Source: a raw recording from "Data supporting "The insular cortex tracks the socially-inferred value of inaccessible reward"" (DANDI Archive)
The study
The authors image the anterior insular cortex of male mice trained that a cue predicts chocolate milkshake. On separate days the reward is out of reach while three, one or no other mice can get it; innocuous and painful stimuli follow. They ask how the insula represents a reward only others can reach, and whether exclusion changes responses to pain.

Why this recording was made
It is one of many touch and pain tests, here after a one-mouse exclusion session, and was not chosen for what it shows. Awake wild-type C57BL/6J male Cage20-M1, intermediate rank; head-mounted one-photon miniscope through a GRIN lens. GCaMP7f brightens when neurons are active. Left: fluorescence, fixed contrast. Right: dF/F of the same field against each pixel's 25th percentile in this clip, -6.4% (black) to +52.5% (white). The clip is 59.7 s, 200 frames, about 0.3 s apart, each averaging 3 raw frames, from 8.2 min into a 21 min recording. A 2.0 g von Frey filament is logged at 14.9 s (approximate). Scale not recorded. The stored movie was motion-corrected, 8-bit and apparently spatially filtered: dF/F is relative and dark halos may be artefacts. One-photon light also includes out-of-focus signal.

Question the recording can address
Does fluorescence in this field change around the filament stimulus compared with the rest of the clip, and if so where and when?

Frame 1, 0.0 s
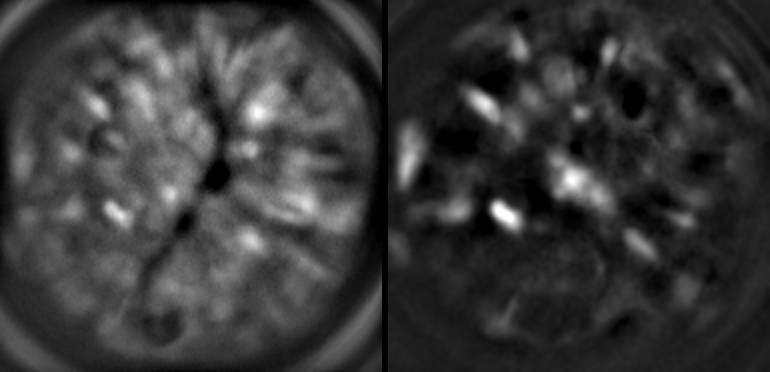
Neurons of the anterior insular cortex are already active here, about 15 s before the logged touch, so any response must be judged against ongoing firing. When a neuron fires, calcium enters through voltage-gated channels and GCaMP7f brightens; pumps then clear the calcium, so the signal outlasts the spikes and blurs bursts together. The unlabelled vessel crossing the field absorbs light and appears as a dark, branching trunk.

From other work, the insula combines touch, pain and visceral signals with motivational state, and is active without any stimulus in awake animals. The 2.0 g filament will bend against the skin and recruit mechanoreceptors, perhaps some nociceptors, whose signals reach the insula through spinal cord and thalamus. The test asks whether this shifts activity here after a session of exclusion from reward.

Activity is sparse: one elongated source, about a fifth of the field's width to the side of the lower vessel, is strongest in dF/F (near +50%), closely followed by a cluster near the vessel's widest point; two elongated sources farther out on the same side and a few scattered ones are also raised. The cluster may be several cells or overlapping out-of-focus light. Some sources bright in raw fluorescence, including one across the vessel, are not raised in dF/F, so their brightness probably reflects indicator level or steady calcium rather than a current transient.

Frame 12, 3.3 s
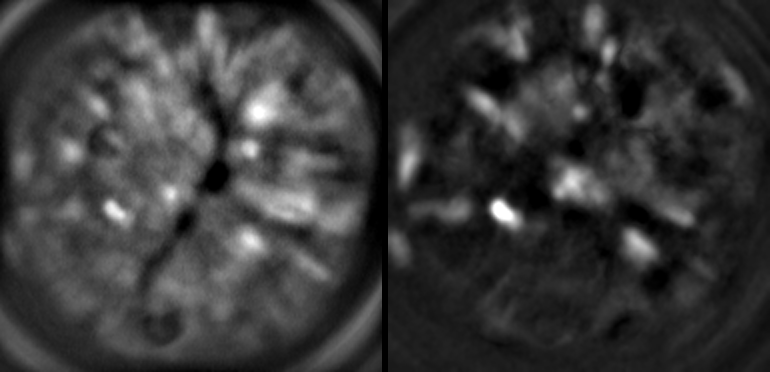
Ongoing insular activity is changing hands between cells well before the filament: some sources wane while others rise, with no common onset. The elongated source at the far side of the field from the vessel's upper stretch fades gradually, as does the tail of the cluster reaching toward the vessel. The strongest source, off to the side of the lower vessel, dips by only about 3 points of its 50% dF/F, then recovers by about 2.7 s, which could mean renewed firing before its calcium had cleared. In mouse visual cortex, GCaMP7f fluorescence halves within about 0.1 s of the stimulus ending (PMC10060165), so these much slower declines fit firing that tapers off; slow clearance or a small focus drift could produce them too.

Across the vessel, a compact source strengthens progressively, and from about 2.1 s another emerges near the vessel's upper end. A streak and a diffuse patch on that side also rise; the patch may be neuropil or deeper cells out of focus, and a blood-volume change could contribute. These spontaneous shifts over seconds are the baseline variability that any touch response must exceed.

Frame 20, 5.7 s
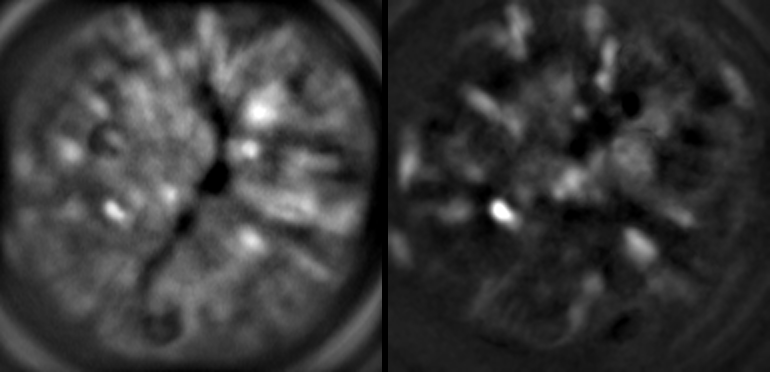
The insula's spontaneous activity keeps redistributing, still about 9 s before the logged touch. The cluster beside the vessel's widest point declines steadily, probably as its cells fire less and pumps remove calcium. The compact source across the lower vessel, which had been strengthening, now fades slightly, and the elongated source at the field's edge wanes too. The strongest source stays near the display's upper limit; since one burst should have decayed by now, its neuron is probably still firing.

Meanwhile, a new source appears from about 4.5 s across the vessel's lower stretch and lengthens into a streak by 5.4 s, perhaps a cell with its processes or several overlapping cells. The source near the vessel's upper end and the diffuse patch across the vessel also strengthen. From about 4.8 s, dF/F falls along the adjoining vessel: a change in vessel calibre or blood volume, slight tissue movement, or a filtering halo could each explain this, so it need not mean neuronal silencing.

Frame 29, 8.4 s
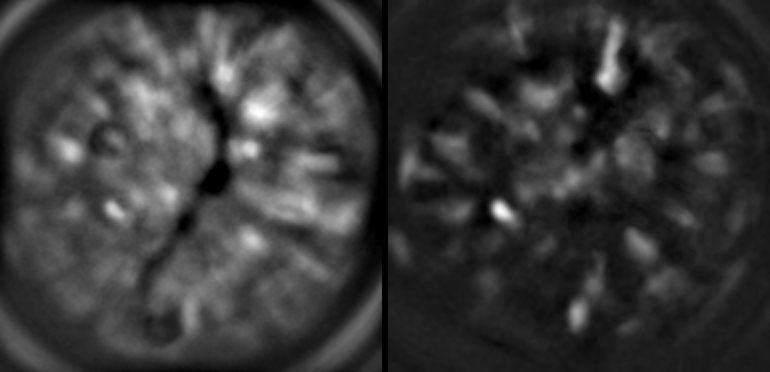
Insular activity is still being handed between cells, about 6.5 s before the logged touch, with onsets staggered rather than shared. The elongated source at the vessel's upper end strengthens over the whole interval, most at the end nearest the vessel, probably through sustained firing. The streak across the lower vessel develops a compact bright end from about 6.6 s while its other end stays dim; this favours separate cells, although calcium rising mainly in one soma would look similar.

A patch on the opposite side of the upper vessel also builds from 6.6 s, and weaker sources emerge toward both edges of the field by 7.5–8.4 s. Meanwhile the cluster at the vessel's widest point, the diffuse patch and the compact source across the lower vessel wane. The strongest source remains high.

A dark dF/F spot between the upper vessel and a bright neighbour fills in by 8.4 s, so that dip was reversible; vascular change, movement or reduced firing all remain possible.

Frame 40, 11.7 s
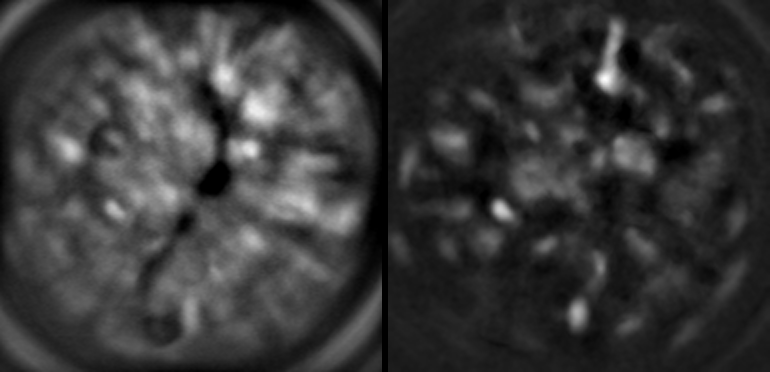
Spontaneous insular firing now includes a clear burst-like event, still about 3 s before the logged touch. A source beside the lower vessel brightens sharply between 9.0 and 9.6 s, from about 10% to 27% dF/F, then declines slowly, losing only about 40% of that peak by 11.7 s. The fast rise fits calcium entering during a brief burst; the decline is much slower than GCaMP7f alone would give, so continued spikes, slow clearance or overlapping light probably prolong it. Just across the vessel, the dim end of the earlier streak brightens by 10.2 s while its compact end changes little, which strengthens the case for separate cells. Weaker sources nearby follow from about 10.5 s, so local activity is close in time but not synchronous.

The long-active strongest source gradually dims, probably as its neuron slows. Near the vessel's widest point, the cluster's vessel-side tail fades while a broader, blurred patch rises, and the diffuse patch across the vessel strengthens by 11.7 s; both may include neuropil or deeper cells. A dark dF/F spot below the cluster appears around 10.2 s and partly refills, so a vascular change, movement or filtering remains as plausible as reduced firing.

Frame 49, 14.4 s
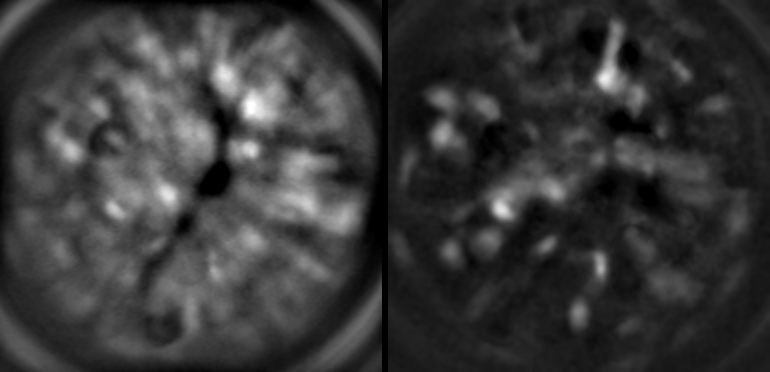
Activity in the insula is shifting to new cells just before the logged touch. The strongest source begins to broaden here: the dim area along its upper side climbs from about 8% dF/F at 12.0 s to 29% at 14.4 s, also in raw fluorescence, probably as a neighbouring neuron starts firing. Between it and the vessel's widest point, the blurred patch thins from 12.6 s while a focal source sharpens, clear by 14.4 s in raw fluorescence too, so a neuron probably becomes active as the surrounding neuropil or deeper signal wanes. Farther from the vessel, several neighbouring sources strengthen in sequence, one by 12.6 s and others mainly by 13.8–14.4 s, consistent with loosely linked firing.

Across the upper vessel, a compact source recovers from below baseline from about 13.5 s. Lower down, the diffuse patch dims while a faint band grows toward the field's edge and dark dF/F areas deepen beside it. A straight-edged step near that edge hints at motion-correction shifts, so movement or blood volume could contribute.

Several gains are largest at 14.4 s, about half a second before the nominal touch. Because that time is approximate, early contact or anticipation cannot be excluded, but changes starting by 12.6–13.5 s fit ongoing activity better.

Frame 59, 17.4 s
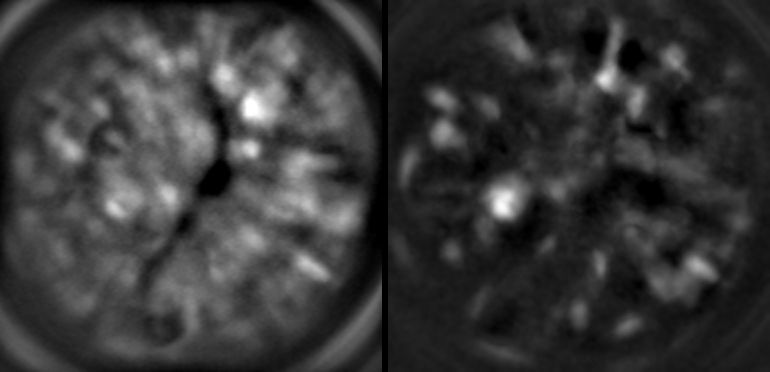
Insular activity goes on reorganising through the logged touch as a local, mixed change rather than a field-wide response, and much of it had begun beforehand. The brightest source keeps broadening until about 17 s, but roughly 60% of the rise in its upper part precedes 14.9 s. A neighbouring neuron probably joins it, although stronger firing with out-of-focus light could look similar. A compact source across the upper vessel and a patch across the lower vessel likewise began rising at about 13.5–14.1 s and peak at 15.6–16.5 s. The focal source toward the vessel and a round neighbour of the brightest source fade.

The better candidate for a touch-timed event is an elongated source beside that patch: it climbs from about 2% dF/F at 14.4 s to 30% at 17.4 s, half-way by 15.9 s and clearly in raw fluorescence, which favours new calcium entry. Two sources flanking the upper vessel gain less, mainly from 15–16 s, while the blurred band across the vessel wanes.

These few late onsets fit recruitment by the filament or associated arousal or movement. They also resemble the earlier spontaneous hand-offs, so one trial cannot assign them to touch.

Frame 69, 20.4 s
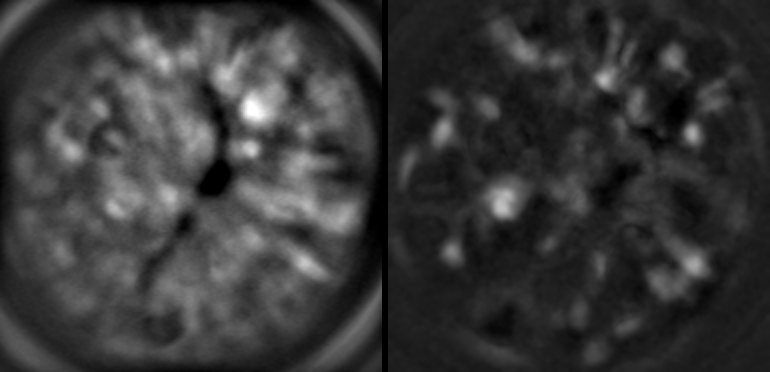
Insular activity keeps passing between cells 3–5.5 s after the logged touch, with no field-wide surge. The brightest source declines gradually, its core dimming while its outline persists, so its neuron or neurons probably fire less as pumps clear calcium. That source was already active before the touch, so its fading need not mark the end of an evoked response.

Across the upper vessel, a compact source appears around 18.9 s and strengthens to 20.4 s, and a fainter group joins it near the field's edge by 19.5 s. On the opposite side, a small source dims, then rebounds from 19.5 s, consistent with renewed firing, and another sharpens by 20.4 s. These late, staggered onsets fit ongoing hand-offs better than a direct tactile volley, though delayed arousal is possible.

Dark dF/F areas flanking the upper vessel fill in as fine parallel streaks appear there, suggesting tissue movement or vascular change rather than neuronal firing alone.

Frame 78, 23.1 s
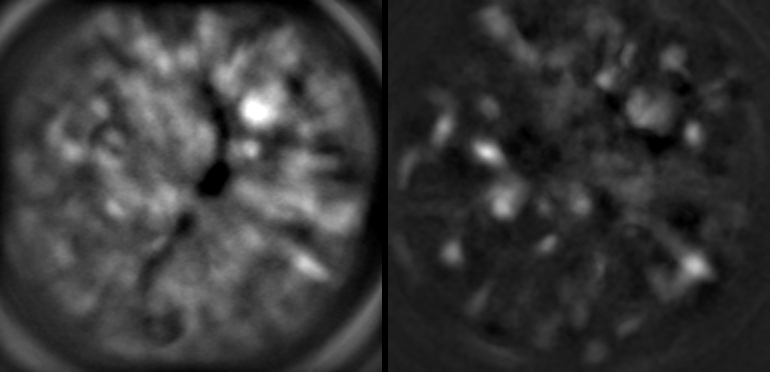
Insular activity passes to new cells 6–8 s after the logged touch, too late and too staggered for a direct tactile volley. Beside the fading brightest source, an elongated neighbour emerges at about 21.6 s and climbs to 23.1 s, probably as its neuron fires repeatedly and calcium accumulates. A thin curved strand runs from the brightest source toward a smaller one around 21.3–22.2 s, then weakens; it could be a calcium-filled process, but a vessel edge or slight movement is possible.

Across the upper vessel, the cell or cells brightest in raw fluorescence now rise in dF/F, spreading from 21.0 s to a broad patch by 22.2 s. Firing may be joining their high baseline signal, but adjoining dark areas fill on one side and deepen on another, so tissue displacement probably contributes.

Near the vessel's widest point, diffuse signal gives way to two small focal sources by 23.1 s. Across the lower vessel, the elongated source persists while its neighbouring patch fades, consistent with separate cells.

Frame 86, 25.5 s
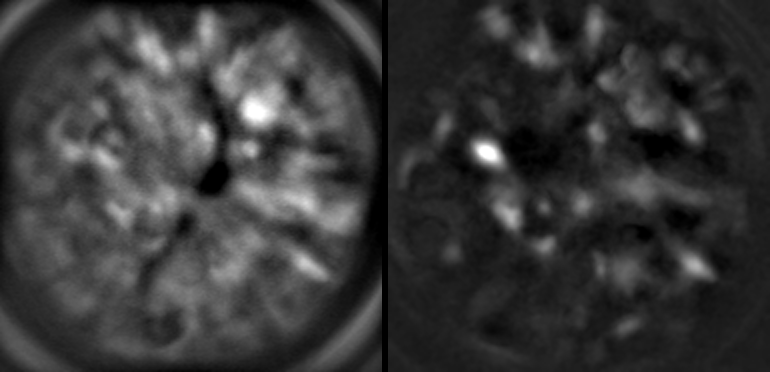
Insular neurons keep trading activity 8–10.5 s after the logged touch, now with some of the strongest transients so far. The elongated neuron that began rising at about 21.6 s climbs to the display's upper limit by 25.5 s, probably because firing outpaces calcium clearance. The formerly brightest source beside it loses its rounded upper part while a narrower lower end persists, supporting separate overlapping cells, one of which is quieting.

Beside the upper vessel, a compact source appears at 24.0 s and grows steadily. Two more strengthen beyond the vessel's upper end, mainly from 24.6 s. All three also brighten in raw fluorescence, favouring new calcium entry.

Across the vessel, a diffuse band strengthens by 24.0 s and holds, while a blurred patch emerges lower down from 24.6 s; neuropil or deeper cells may contribute. Adjacent dark dF/F areas deepen, so blood-volume change, movement or filtering may too. This late, staggered recruitment resembles the pre-touch hand-offs, though delayed arousal remains possible.

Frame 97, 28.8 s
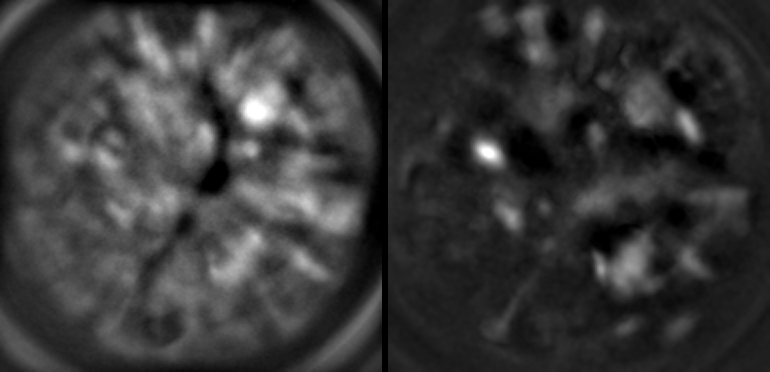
Insular activity now concentrates in a group across the lower vessel, 11–14 s after the logged touch. The blurred patch there builds steadily over the whole interval and brightens in raw fluorescence too, favouring real calcium entry. A narrow source on its vessel-side edge stays distinct, so several cells are probably active together, with out-of-focus light filling between them. Its elongated neighbour toward the field's edge fades as the patch rises, another staggered hand-off.

The strongest neuron stays high, so its firing probably continues, while the narrower source beside it and the small focal sources near the vessel fade. Across the upper vessel, an elongated source strengthens gradually.

From 28.2 s a thin bright line follows one wall of the lower vessel, whose course and width barely change, so a shift of the whole vessel is unlikely; an active process or cell along the wall, a one-sided wall change or a slight focus change remain possible. Elsewhere dark dF/F areas deepen and a band near the field's edge ends in a straight border, so small shifts may still contribute to the broader, blurred gains. The late, gradual timing still does not suggest a direct touch response.

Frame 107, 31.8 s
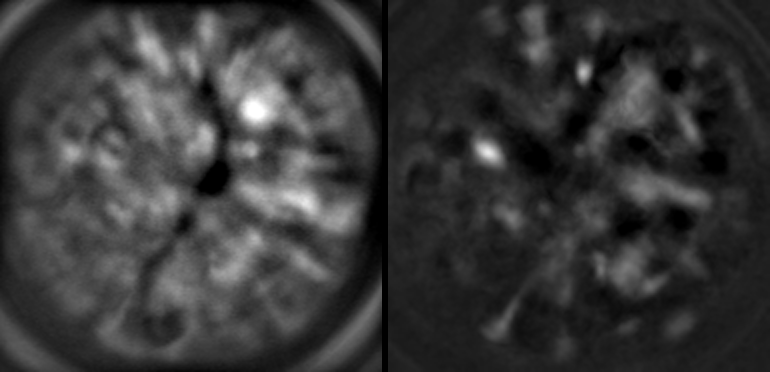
Insular activity moves on to new cells 14–17 s after the logged touch, still one source at a time. A compact source beside the vessel's upper end appears at about 29.4 s, climbs to a peak near 30.6–30.9 s and then eases. It brightens in raw fluorescence too, so a neuron probably fired a short train of spikes. The long-dominant neuron on that side of the vessel dims steadily, as its firing slows and pumps catch up, and the group across the lower vessel also fades.

Across the vessel's widest point, the diffuse band breaks up: its vessel-side part wanes while a defined streak emerges from 30.3 s, probably active cells replacing out-of-focus signal.

The bright line along the lower vessel strengthens to about 30 s on one wall only, while the opposite wall does not darken. That argues against simple sideways movement, but a narrowing from one side or calcium in a process along the wall would both fit. The patch across the upper vessel spreads down along the vessel with a fine, wrinkled texture, as slight displacement of very bright cells could produce, so its gain cannot be read as firing alone.

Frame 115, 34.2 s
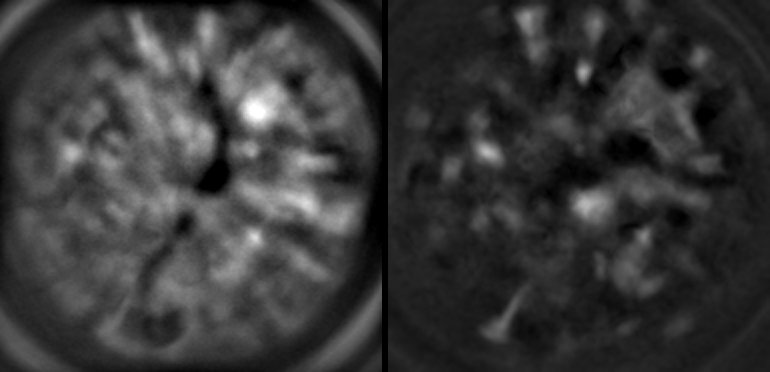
Insular activity shifts again 17–19 s after the logged touch, with a new source beside the vessel just below its widest point. This source emerges by 32.7 s, climbs until about 33.3–33.9 s and then holds, probably as one or more neurons fire repeatedly and calcium outpaces clearance. The adjoining narrow stretch of vessel also becomes less dark in raw fluorescence, so a calibre change or tissue shift may add to the rise, although the vessel a little farther down stays equally dark.

Across the lower vessel, the broad group keeps fading while a compact source at its vessel-side end sharpens from about 33.0 s, also in raw fluorescence, favouring separate cells within it. The long-dominant neuron continues to dim as two small neighbours strengthen, one by 32.7 s and another by 33.3 s. Sources beyond the vessel's upper end rise too.

The upper part of the bright line along the lower vessel recedes, so that change was partly reversible; calcium in a process along the wall would reverse too, so this does not settle its cause. The staggered onsets again resemble the pre-touch hand-offs.

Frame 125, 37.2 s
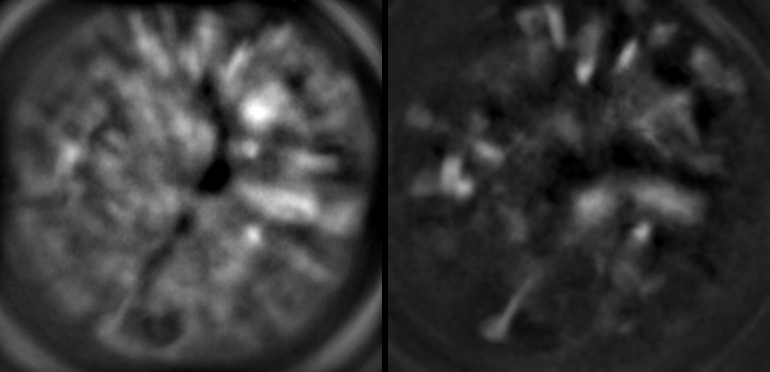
Insular activity builds in several separate places 19–22 s after the logged touch, most of it after 35.5 s, and over a larger area than around the touch: 1.5% of the field gains more than 10 points of dF/F within about a second, against 0.8% then. Across the vessel's widest point, the diffuse streak condenses into a strong, elongated source, rising fastest after 36.3 s and brightening in raw fluorescence too. Its cell or cells are probably firing repeatedly, so calcium outpaces clearance. The adjacent source just below the widest point holds until about 35.7 s and then eases, which suggests it belongs to different cells.

Across the upper vessel, a narrow source appears at about 35.7 s and climbs steadily, also in raw fluorescence. On the opposite side, a small group rises from 36.3 s as its previously brighter neighbour fades, another local hand-off. The compact source across the lower vessel sharpens as the group around it wanes.

The bright line along the lower vessel lengthens by 35.7 s and then retracts, again on one wall only, so its cause stays open. These clustered but staggered rises could reflect a change in arousal, though their delay argues against a direct touch response.

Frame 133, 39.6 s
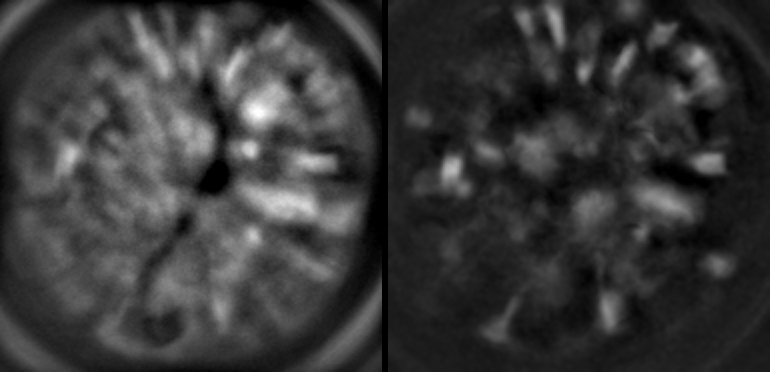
Insular activity spreads to several new cells 22–25 s after the logged touch as earlier sources quiet. Well below the compact source across the lower vessel, an elongated source emerges by 38.1 s and climbs steadily. Another near the field's edge, level with the vessel's widest point, rises mainly after 38.7 s. Both brighten in raw fluorescence too, so calcium is probably accumulating during repeated firing. A curved group near the edge across the upper vessel builds from 38.4 s, probably several neighbouring cells becoming active together.

The strong elongated source across the widest point holds until about 38.4 s and then eases, while the compact source below it fades, consistent with slowing firing and calcium clearance.

On the opposite side, a diffuse patch grows beside the vessel as dark dF/F at the widest point partly fills. Neuropil or deeper cells may contribute, and vascular change or movement cannot be excluded; the retreat of the lower vessel's bright line does not decide between them. Staggered onsets still favour ongoing hand-offs over a touch response.

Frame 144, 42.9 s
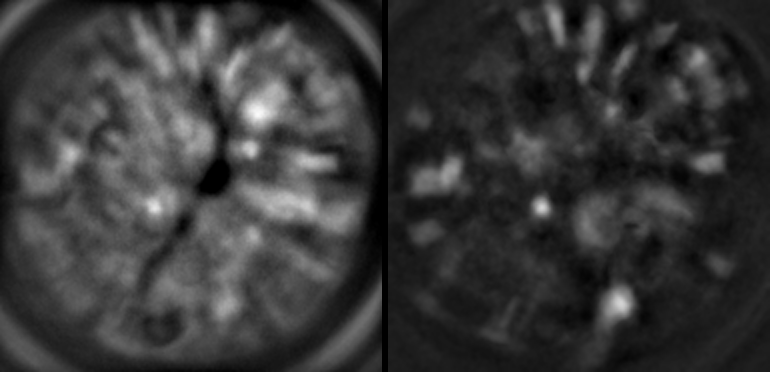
Insular activity passes to a new neuron 25–28 s after the logged touch. On the side opposite the elongated sources, a compact, round source appears beside the lower vessel by 40.8 s, climbs fast to about 42.3 s and then nearly levels off. It is sharp and equally clear in raw fluorescence, so it is probably one in-focus soma whose repeated firing brings calcium in faster than pumps remove it.

Across the lower vessel, the elongated source that emerged at 38.1 s becomes rounder and stronger as a faint tail develops below it, perhaps a second cell or a process. Near the opposite field edge, a neighbour of the bright source there rises from 41.7 s, and another is visible by 42.9 s.

The patch just below the vessel's widest point swells along its lower side until about 40.8 s, then fades along with the streak beside it. The bright line along the lower vessel weakens again, which would fit either falling calcium in a process along the wall or a small vascular or focus change. Staggered onsets still give no sign of a touch-locked response.

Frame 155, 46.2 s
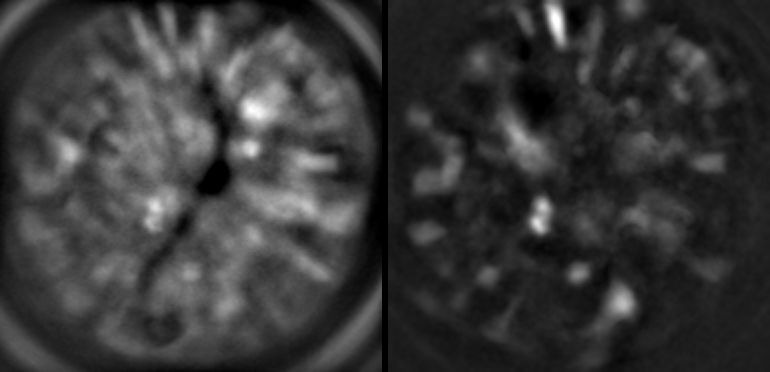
Insular activity spreads to a second neuron 28–31 s after the logged touch, right beside the compact soma that had just risen. This neighbour appears by 43.5 s, matches the first by about 45.0 s and exceeds it by 46.2 s. The first dims slightly until 45.9 s; then both step up together at 46.2 s. Both are distinct in raw fluorescence, so they are probably two touching somata, the second firing repeatedly as the first slows. The shared step could reflect common input or light spilling between touching cells; one sequence cannot tell.

Beyond the vessel's upper end, an elongated source climbs steeply after 44.4 s. Two small sources flanking the lower vessel also emerge, the clearer one from 45.0 s on the far side. The rounded patch below the vessel's widest point keeps fading.

On the somata's side, a diffuse patch sharpens into a streak while dark dF/F deepens beside it. Firing may contribute, but tissue shift, vascular change or filtering could too. The staggered onsets still match ongoing hand-offs.

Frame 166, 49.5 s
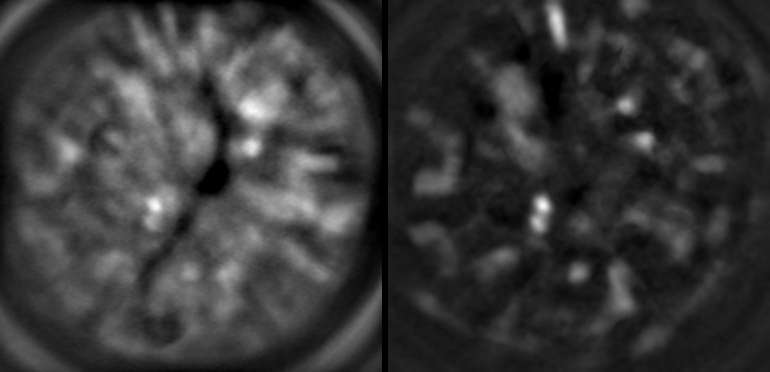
Insular activity swings back within the touching pair of somata 31–35 s after the logged touch. The dimmer soma at 46.2 s, apparently the first to have fired, brightens by 47.4 s, peaks around 48.0–48.3 s and leads as its neighbour fades. This alternation supports two separate neurons, the leading one probably firing again before its calcium had cleared.

Across the upper vessel, two compact sources emerge by 47.4 s and strengthen over the next second. They lie on or beside the cells brightest in raw fluorescence, so new firing is likely, though a slight shift of such bright cells could also raise dF/F at their edges.

On the somata's side, the streak fades while a broad patch grows at its upper end, also in raw fluorescence. Calcium entry probably contributes, but the neighbouring dark area narrows toward the vessel and thin arcs appear along the field's lower rim, both suggesting tissue movement.

The elongated source beyond the vessel's upper end dims slowly. There is still no field-wide surge.

